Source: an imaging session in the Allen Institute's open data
# A motor cortex neuron that did not learn, and the neighbours that marked the end of drinking

For 25 minutes, one neuron in a mouse's motor cortex controlled the animal's access to water. When the cell fired hard, a drinking port slid toward the mouth. Mice usually learn within minutes to drive such a cell harder. This cell went on bursting about once a minute, as it had at rest, with no detectable regard for when a burst would be useful. Only 23 of 96 trials ended in water.

That failure makes the surrounding circuit unusually easy to read. Rewards came at irregular times, and failed trials left the port stranded at many different distances, so events that normally arrive together came apart. Two neighbouring cells that appear to answer the starting tone turn out to follow the retreat of the port, and only when it has come more than about halfway. Most neighbours fall quiet when drinking begins. Three tend to fire when it ends, whether it has lasted a few seconds or much longer.

## The circuit and the experiment

Layer 2/3 of motor cortex is a network of excitatory pyramidal neurons, held in check by local inhibitory cells. It combines input from sensory cortex and thalamus and passes the result to the deeper neurons that project to the brainstem and spinal cord. A brain–computer interface tests how flexible this network is, by making reward depend on one chosen cell, the conditioned neuron.

Daie and colleagues (2026, bioRxiv preprint) describe the task. Across their sessions, success rose by an average of 23 percentage points within 40 trials, and the conditioned neuron's activity roughly doubled while most other cells changed little. In their apparatus, a pole on the port lets the whiskers feel its approach.

Here the animal was a head-fixed, ten-month-old female whose excitatory neurons made the calcium indicator GCaMP6s. A two-photon microscope followed 23 hand-picked cells, 125 µm deep in primary motor cortex, through four minutes of rest and then the task. "Neighbours" below means the 22 cells that shared the 0.8 mm field of view with the conditioned neuron. Responses are given as percentages of a cell's baseline fluorescence. An "event" is an abrupt rise six times larger than the noise, and probably reflects several spikes.

Each trial began with the port withdrawing, followed 0.18 seconds later by a tone. For the next ten seconds, fluorescence above a threshold in the conditioned neuron advanced the port in steps of about half a millimetre. Eleven steps, or 6 mm, brought it into position, and a lick then released water. The next trial began several seconds later, once the cell was back below threshold.

## The conditioned neuron kept its own schedule

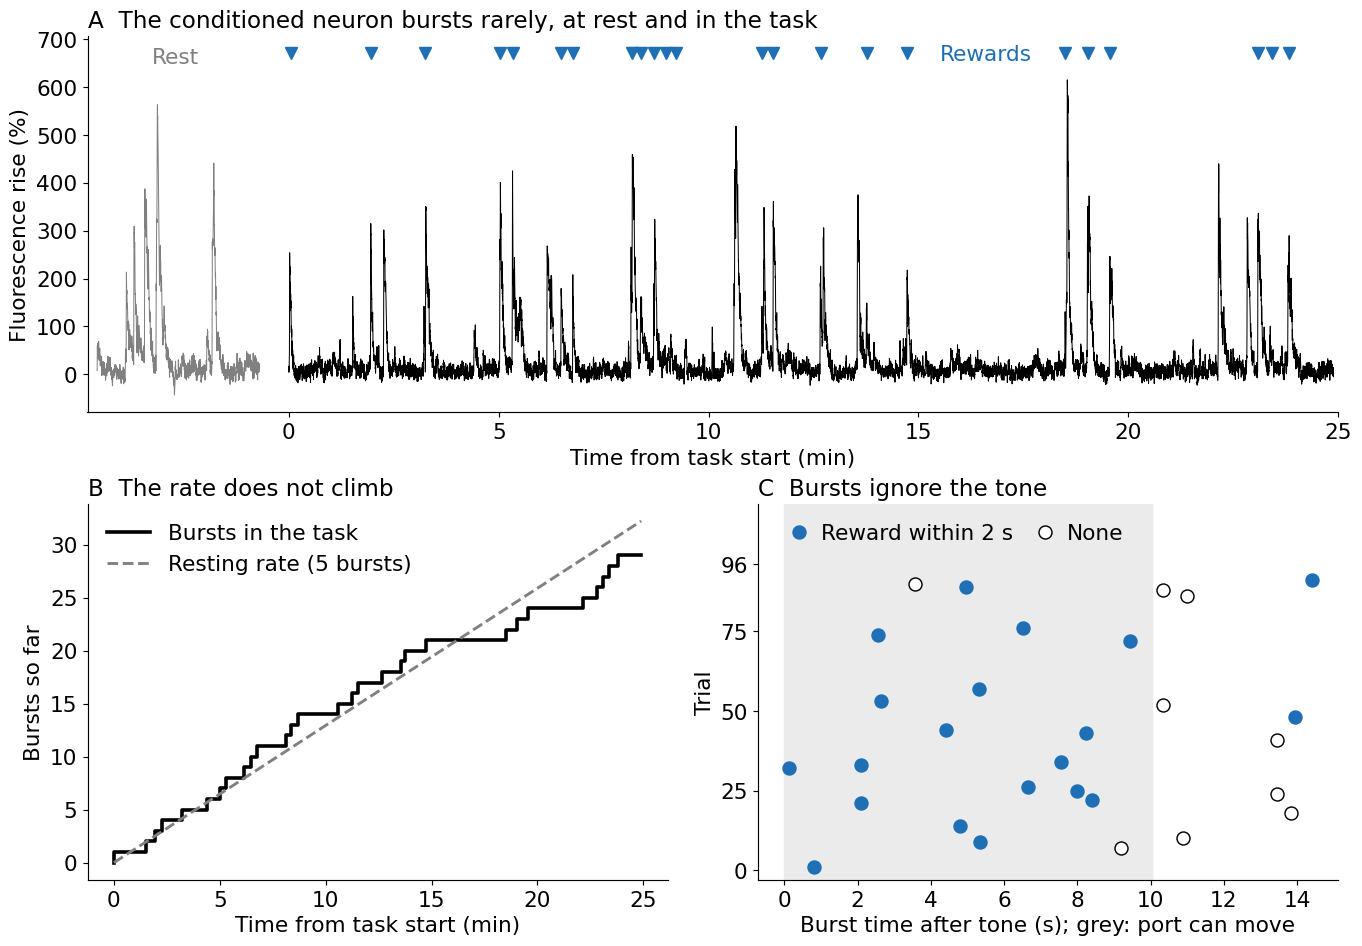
The conditioned neuron was quiet most of the time and occasionally very active (panel A). It produced 29 bursts, defined as episodes in which its fluorescence at least doubled. The median burst peaked 315% above baseline and took about seven seconds to fade. Bursts came a median of 34 seconds apart, about as irregularly as random events would, and the longest wait was 226 seconds.

One well-timed burst was enough for a drink. Twenty of the 23 rewards followed a burst within two seconds, with a median delay of 0.94 seconds. Two of those bursts began just as a pause ended and carried into the next trial.

Yet the cell did not burst more. Its rate was 1.2 per minute in the task and 1.3 at rest, although the resting figure comes from only five bursts (panel B). The three thirds of the task held 12, 9 and 8 bursts, and their size showed no trend. Nor did the cell favour the useful moments, though so few bursts could hide a twofold preference (panel C). It burst 1.4 times a minute while the port could move, and 1.5 times a minute in the pauses after failed trials, when it could not. A cell bursting at random at the resting rate would catch 19% of ten-second windows. This one earned water with a burst on 21% of trials.

One stretch does look like learning. Successes rose from 3 in the first 20 trials to 9 in the next 20, a gain as large as the published average. That difference could be chance (p = 0.08), two of the nine involved no burst, and the remaining 56 trials brought only 11 rewards. Two small reductions of the threshold late in the session, which roughly offset a slight dimming of the cell, did not change the picture. The mouse still wanted the water, and collected every reward within 0.16 seconds of the port's arrival.

Why no lasting learning occurred cannot be settled from one session. The feedback was noisy, because small flickers also moved the port. Of 537 steps, 63% fell outside bursts, and the port advanced on 67 of the 73 failed trials, by a median of three steps over all failures. Some of those flickers may be weak firing, while others are probably noise or light from surrounding tissue. A low threshold is an unlikely culprit, however. Mice in the published task learned with it set at the cell's median resting fluorescence, and here it started about 10% above that. My guess is that rare bursts, earning less than one reward a minute, gave the circuit too few chances to identify the input worth strengthening.

## Bursts arrived without warning from the neighbours

A burst could be the local sign of something widespread, such as a surge of arousal. The neighbours give no hint of that. In the second before a burst they produced 3.8 events per cell per minute, against 3.6 at comparable times. None changed reliably just before or at burst onset. Their combined pattern predicted bursts no better than chance in held-out stretches of the session. The same cells identified the end of a drink almost perfectly, so they were capable of carrying a readable signal.

The conditioned neuron was also nearly independent of them from moment to moment, with a mean correlation of 0.02 away from rewards and a maximum of 0.2. Its bursts may depend on inputs that few of these cells share, or on an intrinsic tendency to turn modest input into prolonged firing. Twenty-two cells are a tiny sample, and close partners could easily have been missed. But if no common network state leads to a burst, the mouse may have no easy action or state to repeat in order to get one.

## Two apparent tone cells followed the port's retreat

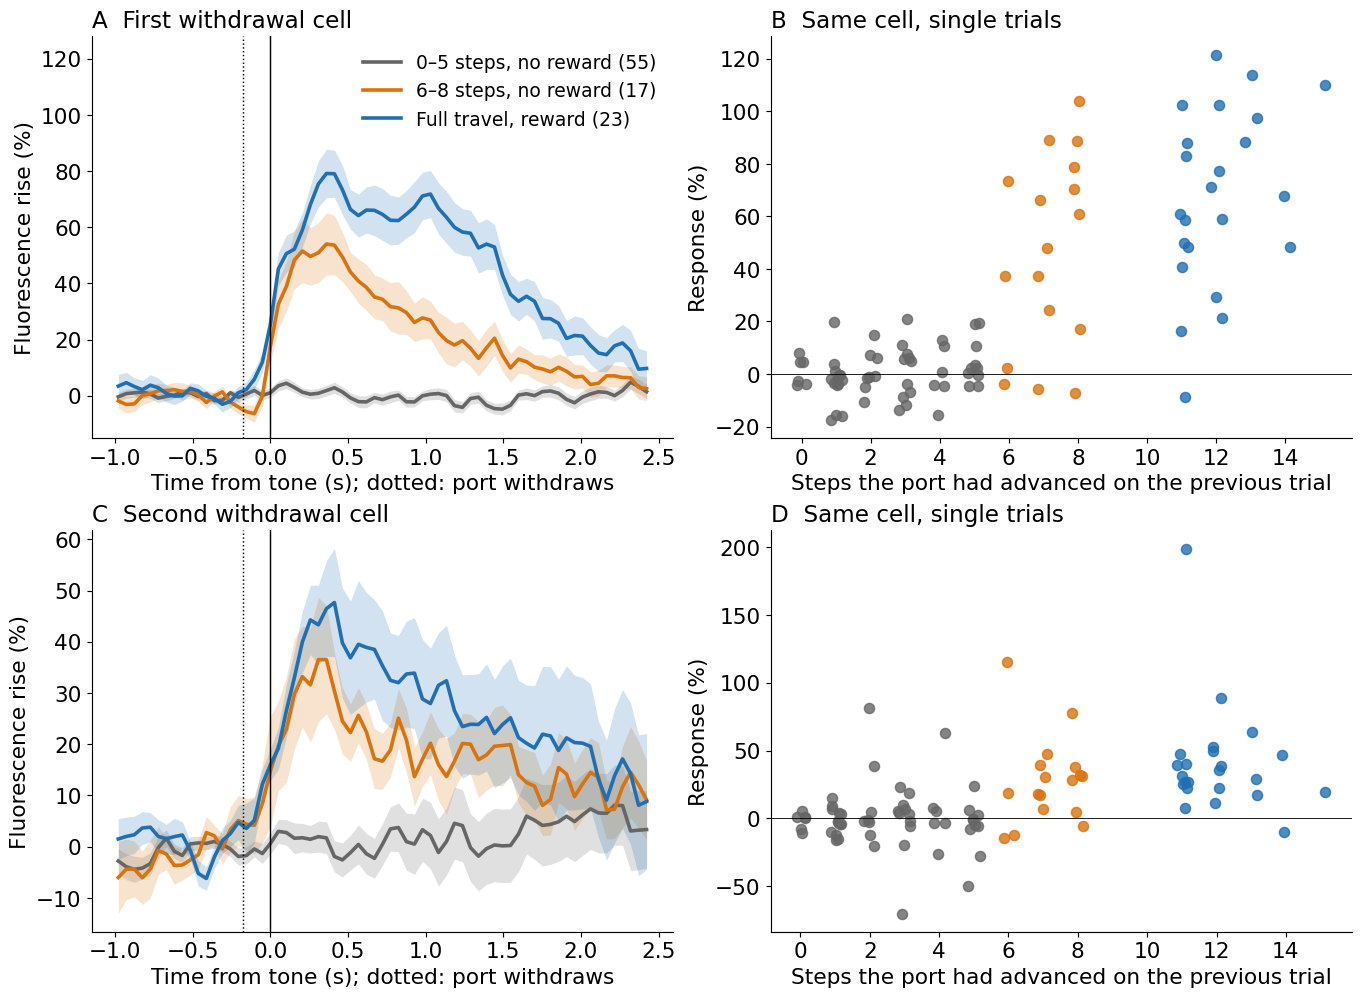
Averaged over all trials, two neighbours responded strongly at the start of a trial, and they would ordinarily be called cue cells. The tone was the same each time, however, and their responses were not. What mattered was where the previous trial had left the port, judged from its step count.

When the port had advanced five steps or fewer, the first cell did essentially nothing, with a mean response of 1% over 55 trials. When it had advanced six to eight steps, still short of any water, the response was 46%. After a full, rewarded approach it was 67%. The cell exceeded a 20% response on 1 of 55, 12 of 17 and 21 of 23 such trials respectively. The second cell behaved in the same way, with mean responses of 0%, 28% and 40%. In both, the response appeared at about six steps, a little over 3 mm (panels B and D).

Memory of a reward cannot explain this, because the difference is clear among failed trials alone (p < 0.001 for each cell), and it held in both halves of the session. The first cell began to brighten about 0.1 seconds after the withdrawal command and was roughly a third of the way to its peak when the tone sounded, though this timing could be off by 0.1 seconds. Brain movement, sampled about once a second, was no greater after the intermediate withdrawals than after the short ones, and most other cells barely changed. On the 55 trials with little or no withdrawal, none of the 23 cells gave a reliable increase to the tone.

One possible mechanism is touch. Beyond a certain point the port assembly may enter the whiskers' reach, so that its quick retreat sweeps or releases them. Whisker deflection is known to activate frontal motor cortex shortly after sensory cortex (Mayrhofer and colleagues, 2019, Neuron). Neither cell responded to forward movement through the same near zone, whether a single step or the rush of a rewarded approach, so the retreat's direction or greater speed may matter. Touch remains a guess: a longer withdrawal is presumably also louder, and could provoke a movement by the mouse.

This dependence would be hard to see in a mouse that succeeds on nearly every trial, because the port would always retreat from the same place. Some trial-start activity in such animals may likewise be a response to the apparatus moving.

## Drinking quietened most of the population

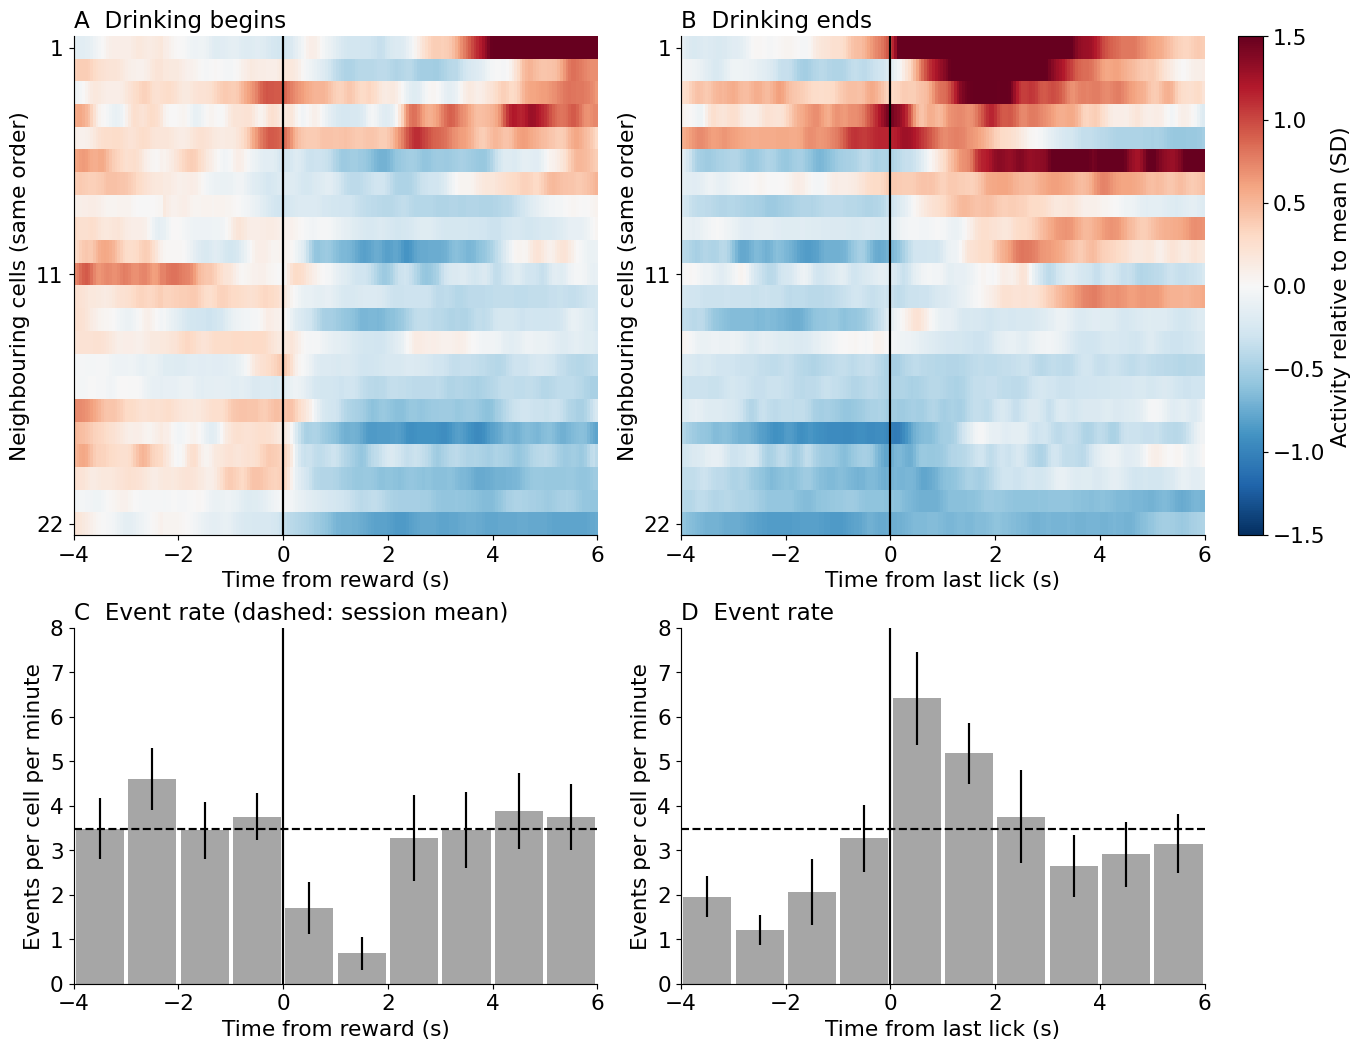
The mouse licked about seven times a second for a median of 5.1 seconds after each reward. Although this was vigorous movement, most of these motor cortex cells became less active (panels A and C). The neighbours' event rate fell from a session mean of 3.5 per cell per minute to 1.1 in the first two seconds of drinking, and averaged 1.8 over whole drinks. Neither low value occurred in 2,000 comparisons with the drinking times shifted at random. The early recovery in panel C partly reflects short drinks ending.

Eighteen of the 22 neighbours fell below their usual event rate, and six produced no event at all in 111 seconds of licking. The busiest cell in the sample dropped from 13 events a minute to about one, and had recovered only to 5.5 in the pause between the last lick and the next trial.

Fifteen neighbours were significantly dimmer during drinking, and only one was brighter. But licking moves the brain, here by about 1.6 µm sideways, and even the least active cells dimmed by about 8%. Allowing for this shared loss, probably movement or fading background, roughly halves the number of dimmer cells. It cannot readily account for the missing events. Dimming of that size would hide about 15% of them, whereas half disappeared, and equally large brain movement away from drinks left the rate at a normal 3.5. The end of a trial was not sufficient either, since the rate after failures was 3.4. Seven bursts of the conditioned neuron that fell between trials and earned nothing were followed by a rate of 2.9, not distinguishable from normal. The task program also scheduled blue light 2.25 seconds after each reward, but no stimulation is recorded and the quiet began earlier.

The quiet thus belongs to reward or its consumption, which this task cannot separate. Tongue and jaw movements have their own territory in lateral motor cortex (Mayrhofer and colleagues, 2019). The cells here may serve other movements, perhaps of the whiskers or forelimbs, that pause while the mouse drinks. They could lose their excitatory drive at that moment or be actively inhibited. These recordings cannot distinguish the two.

## Three cells marked the last lick

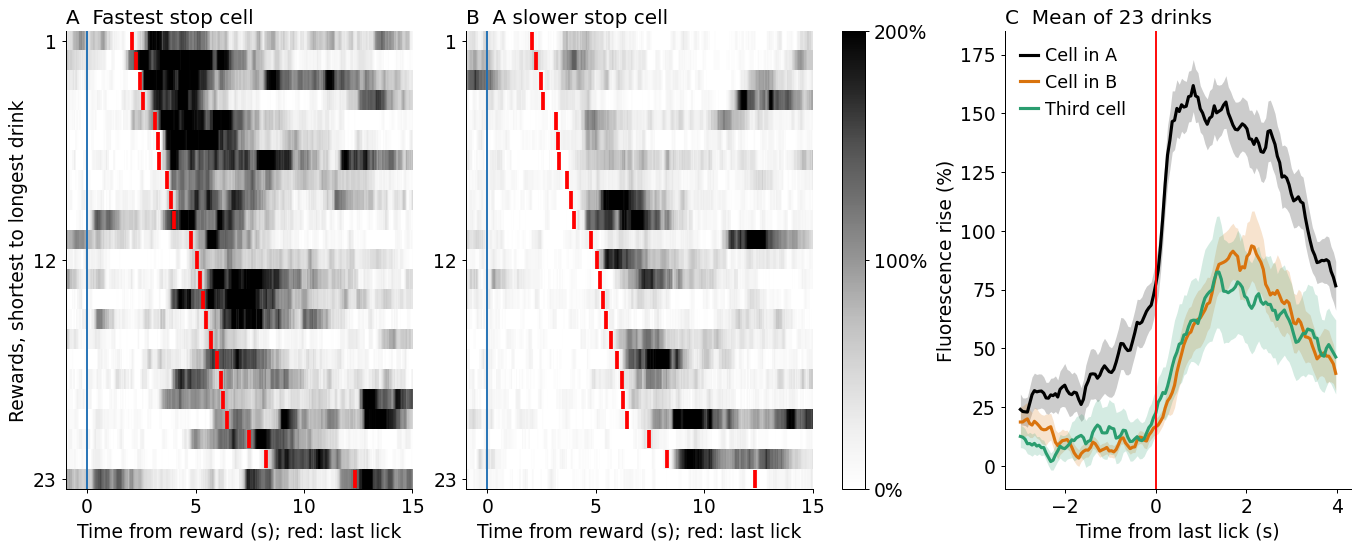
In the two seconds after the tongue's last contact with the port, the neighbours' event rate reached 5.6 per cell per minute, 60% above the session mean. This was no general rebound. Three cells supplied most of the excess, while the other 19 together returned to about their usual rate.

Drinks lasted from 2.1 to 12.4 seconds, which allows a response to stopping to be told apart from a delayed response to water. The three cells followed the stop (panels A and B). Across the last lick their fluorescence rose on average by 94%, 39% and 41% of baseline. When drink lengths were swapped among trials, preserving the typical delay from reward, the rises shrank to 18%, 9% and 4% (p < 0.001 for each). The port was still in place, and the next trial was a median of five seconds away. Daie and colleagues also report activity locked to the end of drinking in this task.

The fastest cell produced an event between half a second before and one second after the last lick on 18 of 23 drinks, where chance predicts about two. Its average response was half complete 0.2 seconds after that lick. The other two reached the halfway point at about 0.5 and 0.7 seconds, and each responded on only about half of the drinks. Two further cells rose at about 1.2 seconds, though their link to the stop itself is less certain.

Do these cells stop the licking? The fastest was already bright a second beforehand on about a quarter of drinks, hence the ramp in panel C. Its steepest average rise came after the tongue's final contact, however, and the other two mostly followed it. It also fired 58 of its 95 events well outside the periods of drinking and their aftermath, so it is no dedicated stop signal. Cerebellar Purkinje cells are known to ramp their activity before licking bouts end (Gaffield and colleagues, 2022, eLife), and such a signal could reach motor cortex through the thalamus. A plainer possibility is that these cells take part in whatever the mouse does next, such as closing its mouth, shifting its paws or whisking again. Release from inhibition might contribute, but it would have to be selective, since several of the most suppressed cells stayed quiet.

## Small groups formed within a mostly independent population

Activity was sparse and uneven. Cells produced between 0.6 and 11.6 events a minute, with a median of 2.8, and the three busiest supplied 36% of all events. Because the experimenter chose the cells, the layer as a whole is probably quieter.

The mean correlation between pairs was only 0.03, and the highest was 0.37. The strongest shared pattern accounted for 11% of the variance, against 6% for independent cells.

Two loose groups were nevertheless visible. Four cells that became active after drinking had a mean correlation of 0.27 with one another. Three that were suppressed by drinking had a mean of 0.24. Between the groups the figure was −0.06. Both groups held together, more weakly, when the periods around rewards were left out (0.17 and 0.19), and when shared background light and brain movement were also allowed for (0.10 and 0.14). Their members therefore share more than a response to water. Common input tied to particular movements would explain this, as would preferential connections within each group.

## The task woke a different cell

Overall activity rose modestly from rest to task, with the median rate going from fewer than two events a minute to 2.8. One neighbour with no control over the port changed far more. It was active, meaning more than 50% above baseline, for 3% of the rest period and 44% of the task. Its event rate rose from 0.5 to 7.2 a minute. It had already reached that level of activity in the first two minutes of the task and held it throughout, which argues against gradual learning or slow drift. The brain moved about twice as much in the task as at rest, but this cell was just as active in the task's still moments. Three other cells, including the first withdrawal cell, went from almost never active at rest to active for 7–16% of the task.

Partnerships changed too. The pattern of pairwise correlations at rest barely resembled that in the task (a correlation of 0.08), whereas equally short stretches of the task resembled the remainder at 0.26 to 0.45. The rest period was brief, so this is a provisional result. It suggests that entering the task recruits a few cells and regroups others, perhaps through a change of movement, posture, attention or long-range input.

## What this session adds

These are observations on 23 cells in one mouse of unknown training history, without measurements of whisker or limb movement, so the fractions should not be taken as typical of motor cortex. Within those limits, the circuit was clearly engaged. Most sampled cells fell quiet during drinking, and a few woke when the task began, registered the port's retreat or marked the end of a drink. The one cell on which the water depended was followed by reward within two seconds on 20 occasions, and it showed no lasting change in how often or when it burst. Prompt reward, in a responsive circuit and a willing animal, was not enough to bring that neuron under control in 25 minutes.

